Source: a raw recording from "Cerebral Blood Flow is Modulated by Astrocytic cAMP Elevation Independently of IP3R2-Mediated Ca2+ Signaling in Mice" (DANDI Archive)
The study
Astrocytes wrap the brain's blood vessels. The authors ask whether raising cAMP in mouse cortical astrocytes changes vessel diameter, and whether this needs calcium release through the IP3 receptor type 2 (IP3R2). cAMP is raised with bPAC, a bacterial adenylyl cyclase driven by blue light.

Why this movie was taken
It is one of many recordings in the collection, from the control group compared with bPAC mice; it was not chosen for what it shows and may be uneventful. Female C57BL/6j mouse, 11 weeks, ketamine-xylazine anaesthesia; somatosensory cortex from above, one-photon macroscope. A red astrocytic calcium indicator brightens when calcium rises; vessels are dark, single cells are not resolved. Left: fluorescence, fixed contrast, gamma 0.7. Right: smoothed change from the first 14 s, black -20%, mid-grey none, white +20%. A 25 ms blue pulse is expected at about 14 s, but its time is not stored or clearly visible in this file. Clip 0 to 89.4 s, 150 frames, 0.6 s apart, each averaging 3 raw frames; excerpt of a longer recording, reduced in size. Blood volume, movement and bleaching also alter brightness; motion and bleaching are uncorrected. Scale and orientation unknown.

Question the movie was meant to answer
In a control mouse, does the astrocyte calcium signal or the appearance of the vessels change around a brief blue-light pulse, and if so when and where?

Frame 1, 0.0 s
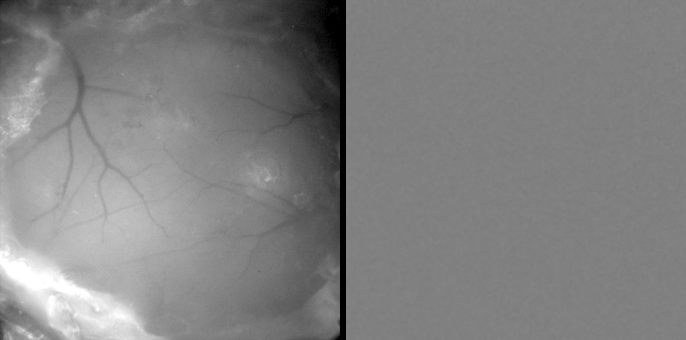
The cortex is at rest here, its astrocytes holding calcium close to baseline while surface vessels carry blood across the exposed somatosensory area. Astrocytes tile the tissue and press endfeet onto the vessels; from other work, Gq-coupled receptors such as those for noradrenaline raise IP3, which opens IP3R2 on the endoplasmic reticulum and releases calcium. Whether that calcium then changes vessel calibre is disputed: endfoot signals have been linked to diameter changes, yet driving a Gq receptor in astrocytes with light raised calcium without dilating vessels beyond controls (PMC10487464). Ketamine-xylazine probably quiets this system, since xylazine suppresses noradrenaline release.

The indicator's glow is the pooled signal of many astrocytes, and the pial vessels stand out as dark branching trees because haemoglobin absorbs light; one thick trunk divides into progressively finer branches, while thinner trees enter from the opposite side. Arteries and veins cannot be told apart safely from this view. The very bright rim is probably tissue or material at the window edge rather than high calcium.

The change map is uniformly near zero, so no calcium wave or blood-volume shift exceeds the noise, though this frame belongs to the reference period. The experiment asks whether blue light alone disturbs this state: without bPAC, the pulse should not directly make cAMP, so any response would have to come from light, heat or spontaneous activity.

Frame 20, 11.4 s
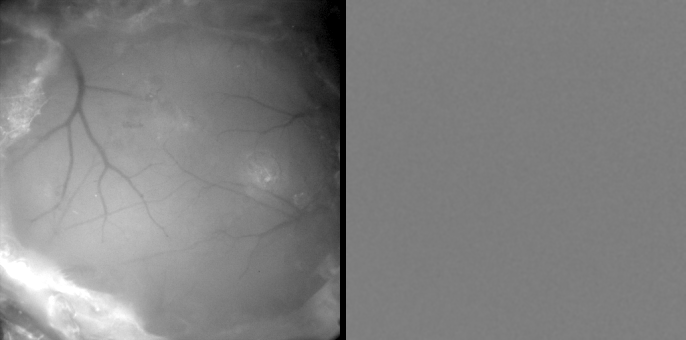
The cortex stays at rest through the 11 s before the expected pulse: the astrocyte population holds its pooled calcium steady, and no wave or local rise stands out from the noise in the change map. Its shade drifts darker by perhaps a percent at most, evenly across tissue and vessels, which fits bleaching of the indicator or a lamp drift better than a fall in calcium. Small calcium events in single processes or endfeet could still be occurring, because averaging over many cells would hide them.

The pial vessels keep the same course and apparent width. In other work, arterioles oscillate slowly at around 0.1 Hz (vasomotion), so this interval would span about one cycle; any such oscillation here is too small to see at this reduced size. This quiet stretch still falls within the reference period, so it sets the baseline and says nothing yet about the response to blue light.

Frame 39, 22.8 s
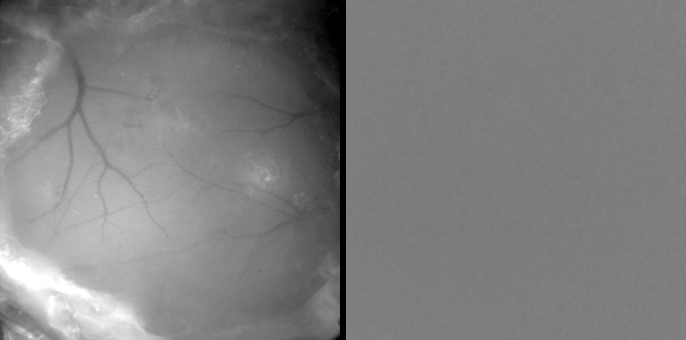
The astrocyte population stays near its resting calcium level through the expected time of the blue pulse and for about nine seconds afterwards. The change map shows no wave, local rise or abrupt dip. The slight darkening of the reference period simply continues at the same pace, about 0.03% per second, and leaves the cortex roughly 0.6% below baseline, with a flicker of a few tenths of a percent on top. A drift that began before the pulse and keeps its slope across it points to indicator bleaching or the lamp rather than to a response.

Receptor-driven calcium release through IP3R2 spreads through astrocytes within seconds in other work, and in a bPAC mouse recorded the same way in this collection the signal starts to climb at about 15 s and gains more than 40% by 19 s. Nothing comparable happens here, which fits a control cortex in which light has no bPAC to activate, although the pulse itself cannot be confirmed.

The pial vessels keep their course, darkness and apparent width. Blue light can relax arteriolar muscle in mice without any opsin, and does so under ketamine-xylazine; the effect depends on energy, and even a single 100 ms pulse at 5 mW was enough (PMC5290324). A 25 ms pulse may deliver too little, but its power is not given here. Very small diameter changes, or calcium events confined to endfeet, would still escape detection.

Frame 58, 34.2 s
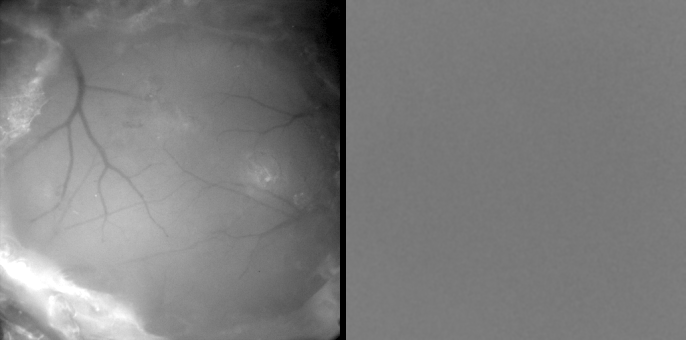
The astrocyte population shows no calcium rise about 20 s after the expected pulse, and no slow response has emerged. The cortex goes on dimming at its earlier pace, from roughly 0.6% to nearly 1% below baseline. A flicker of a few tenths of a percent rides on this drift. It is shared by cortex, vessels and window edge, which fits lamp or camera fluctuation better than astrocytes changing calcium together. Averaged over the interval, the middle of the cortex has fallen about 0.2% further than the margins, a first hint that the drift belongs partly to the tissue or its indicator.

The longer wait adds something, because signalling through cAMP and protein kinase A can build over many seconds, and blood-flow responses in other work typically develop within several seconds of a trigger. A substantial dilation should leave dark bands along the vessel edges in the change map, as more haemoglobin absorbs light there. No such bands appear, and the trunk and main branches keep their width to within about 1%. The control cortex therefore shows neither a delayed calcium rise nor a large vascular change, although small changes in the thinnest vessels could still go undetected.

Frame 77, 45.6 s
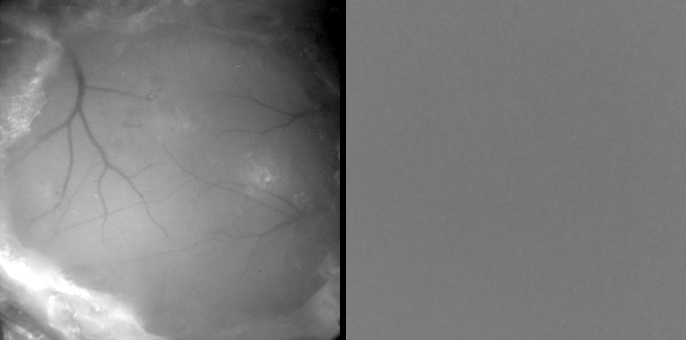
The control cortex stays quiet about 30 s after the expected pulse, with no rise in the astrocytes' pooled calcium signal, while its slow dimming continues. By the end of the interval the cortex lies about 1.3% below baseline, without any moving front. This now clearly exceeds the flicker, but it still lies on the same gentle slope that was present before the pulse, so I would not call it an event. The middle of the cortex is about 0.45% lower than the margins, which lamp drift alone would not produce. Bleaching could cause it, and so could a slight rise in blood volume, because extra haemoglobin in unresolved capillaries would absorb light diffusely, or a slow fall in calcium.

The pial vessels argue against a large haemodynamic change: the trunk and its branches keep their course and apparent width, and no vessel-shaped bands appear in the map. The quiet also shows that no large spontaneous calcium surge crossed this area, which fits low noradrenergic drive under ketamine-xylazine, although this recording does not test that cause.

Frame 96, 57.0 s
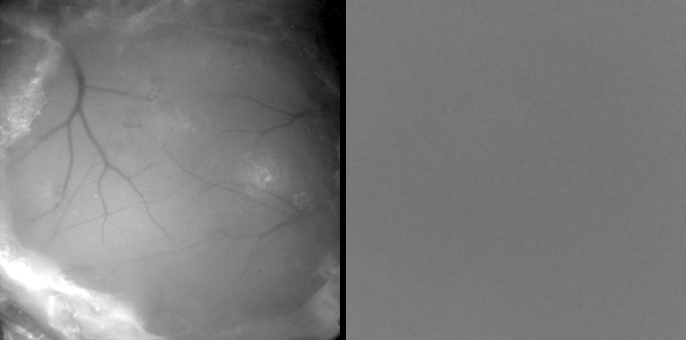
The control cortex remains near rest about 43 s after the expected pulse, with no calcium wave or local surge among its astrocytes. Its slow dimming continues at the same pace, from about 1.3% to 1.6% below baseline. The middle of the cortex is now about 0.6% lower than the window's margins, a gap that has widened gradually rather than opening at one moment.

That unevenness weakens lamp drift as the whole explanation, since a dimmer lamp should lower all fluorescence by a similar fraction. Bleaching where excitation is strongest, a slight diffuse rise in blood volume, or a small fall in pooled astrocyte calcium would each fit, and one fluorescence channel cannot separate them.

The pial trunk and its branches keep their course and apparent width, without vessel-shaped bands in the map, so nothing points to a large dilation. A change this weak, whose slope is the same before and after the expected pulse, gives little reason to link it to the light.

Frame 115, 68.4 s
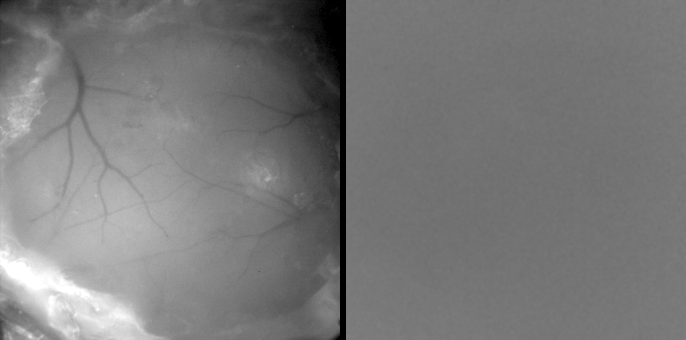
The control cortex still shows no calcium wave or local surge about 54 s after the expected pulse, but its slow dimming goes on. The cortex drops from about 1.6% to 2% below baseline, with the usual flicker. The middle is now about 0.7% lower than the margins, without a moving front. This steady widening confirms the unevenness noted earlier, and makes a uniform lamp drift less sufficient.

Slow bleaching of the astrocytes' indicator is probably the simplest explanation, since indicator-rich cortex could fade faster than the tissue or material at the window edge. Other control recordings in this collection fade in the same way, most strongly in the middle and already before the pulse, which favours such a shared cause. A small diffuse increase in blood volume, or a gentle decline in pooled astrocyte calcium, remains possible.

The pial trunk and its branches keep their course and apparent width, and no vessel-shaped bands appear, so a large dilation or constriction is unlikely. The gradual drift has no onset tied to the pulse, which gives no support for a response to light in this animal.

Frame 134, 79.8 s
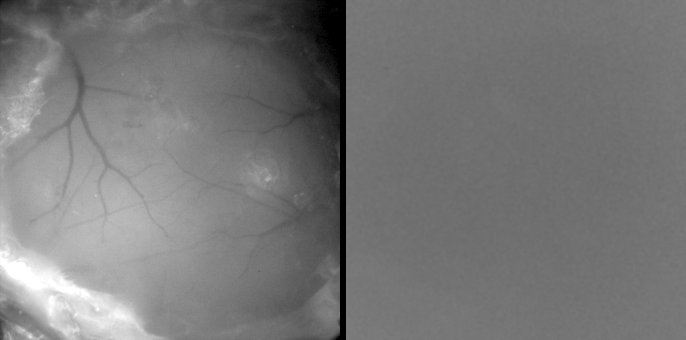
The control cortex continues its slow dimming about 66 s after the expected pulse, and its astrocytes show no calcium wave or local surge. The cortex ends the interval about 2.4% below baseline, down from 2% at its start, with the middle close to 0.9% lower than the margins.

A faint paler streak lies over the hazy bright tissue beyond the end of the trunk's side branch, between the two vessel systems. It stays in place and has built up gradually, reaching only about 0.2% above its surroundings. The tissue there is fading slightly less than its neighbours rather than brightening, so this is not a calcium rise. The brain holds still, so movement is an unlikely cause; tissue with less bleachable indicator, or an overlying layer that fades less, could produce it.

Gradual indicator bleaching remains the simplest explanation for the overall decline, though a small diffuse blood-volume increase or a slow calcium decline is not excluded. The pial trunk and branches keep their apparent width, without vessel-shaped bands in the map. The control therefore still shows no resolvable light-linked astrocyte or vascular response, although very small diameter changes would be missed.

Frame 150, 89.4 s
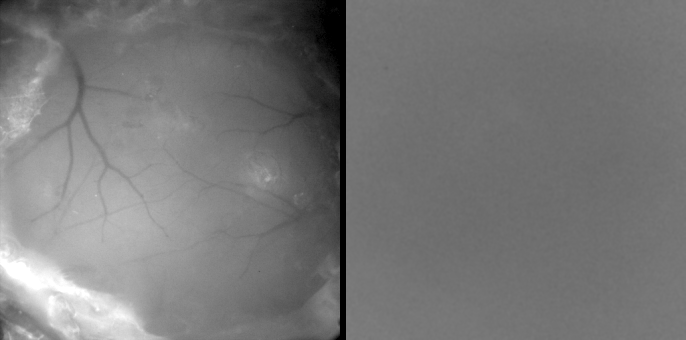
The control cortex ends the clip still near rest, about 75 s after the expected pulse, and nothing new has developed among its astrocytes. The cortex stays roughly 2.2 to 2.6% below baseline, so the slow dimming has levelled off. The faint paler streak stays where it was, only slightly less dimmed than its surroundings, and does not spread as a growing calcium wave would. The pial trunk and main branches keep their course, and their apparent width to within about 1%.

Over the whole clip, the pooled calcium signal shows no rise and the vessels no change in calibre that can be tied to the blue light. That fits cortex without bPAC, where a brief pulse should not directly raise cAMP. The dimming began before the expected pulse and kept nearly the same slope across it, so it is probably bleaching, with a small blood-volume or calcium change not excluded. One animal with an unconfirmed pulse cannot show that light has no effect, and endfoot calcium events, or diameter changes of a few percent in the thinnest vessels, would be missed.

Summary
Astrocytes tile the cortex and wrap its vessels with endfeet. In other work, IP3R2 releases calcium from their endoplasmic reticulum; whether this changes vascular muscle tone is disputed, since light-driven Gq calcium in astrocytes did not dilate vessels beyond controls (PMC10487464). Here the pooled astrocyte indicator signal showed no rise, wave or local surge in the reference period (0 to 14 s), at the expected pulse (about 14 s), by 22.8 s, or at any later time to 89.4 s.

The cortex dimmed slowly from the start, by about 0.03% per second. It lay roughly 0.6% below baseline at 22.8 s, 1.3% at 45.6 s and 2.4% at 79.8 s, then levelled off. The middle of the cortex fell further than the margins, by about 0.2% at 25 s and 0.9% at the end, with no moving front. Bleaching of the indicator is the likeliest cause, but a small diffuse rise in blood volume or fall in calcium is possible.

The pial trunk and its main branches kept their course, and their width to within about 1%, and no vessel-shaped bands appeared in the change map. The cortex therefore stayed close to rest.

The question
The movie answers partly. No astrocyte calcium rise and no vessel change appear around the expected pulse: at 22.8 s, about nine seconds afterwards, the map shows only the slow drift, and the vessels look as they did at 0 s. In a bPAC mouse recorded the same way, the signal had gained more than 40% by 19 s. The dimming began before the pulse and kept nearly the same slope across it, so it does not support a light response.

This fits a cortex without bPAC. However, the pulse is unconfirmed, only one animal is shown, and endfoot calcium events, or diameter changes of a few percent in the thinnest vessels, would be missed. Blue light can dilate arterioles without any opsin under ketamine-xylazine if its energy is high enough (PMC5290324), and the energy used here is not given.

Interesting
1. The cortex dims more in its middle than at its margins, a gap that widens gradually from about 20 s. Indicator-rich tissue may bleach faster, or blood volume may rise or calcium fall slightly. I am sure of the dimming and its pattern, less of its cause; other control recordings in the collection fade similarly. Recording without a pulse, with green-light reflectance and a calcium-insensitive red fluorophore, would separate these causes.

2. The astrocytes show no large spontaneous surge in 89 s, and the trunk and main branches no vasomotion near 0.1 Hz above about 0.4% of their width. Anaesthesia may suppress noradrenergic drive, but averaging could hide small events, and the larger vessels may be veins. I am sure only that large events are absent. Recording the same mouse awake, with two-photon imaging of endfeet and arterioles, would test this.

3. A bright, textured patch near the convergence of the thinner vessels persists without a calcium-like change. It could be indicator-rich or reactive astrocytes, or regrown meningeal tissue. Its persistence is clear, its identity a guess. Depth-resolved imaging followed by GFAP and collagen staining could identify it.

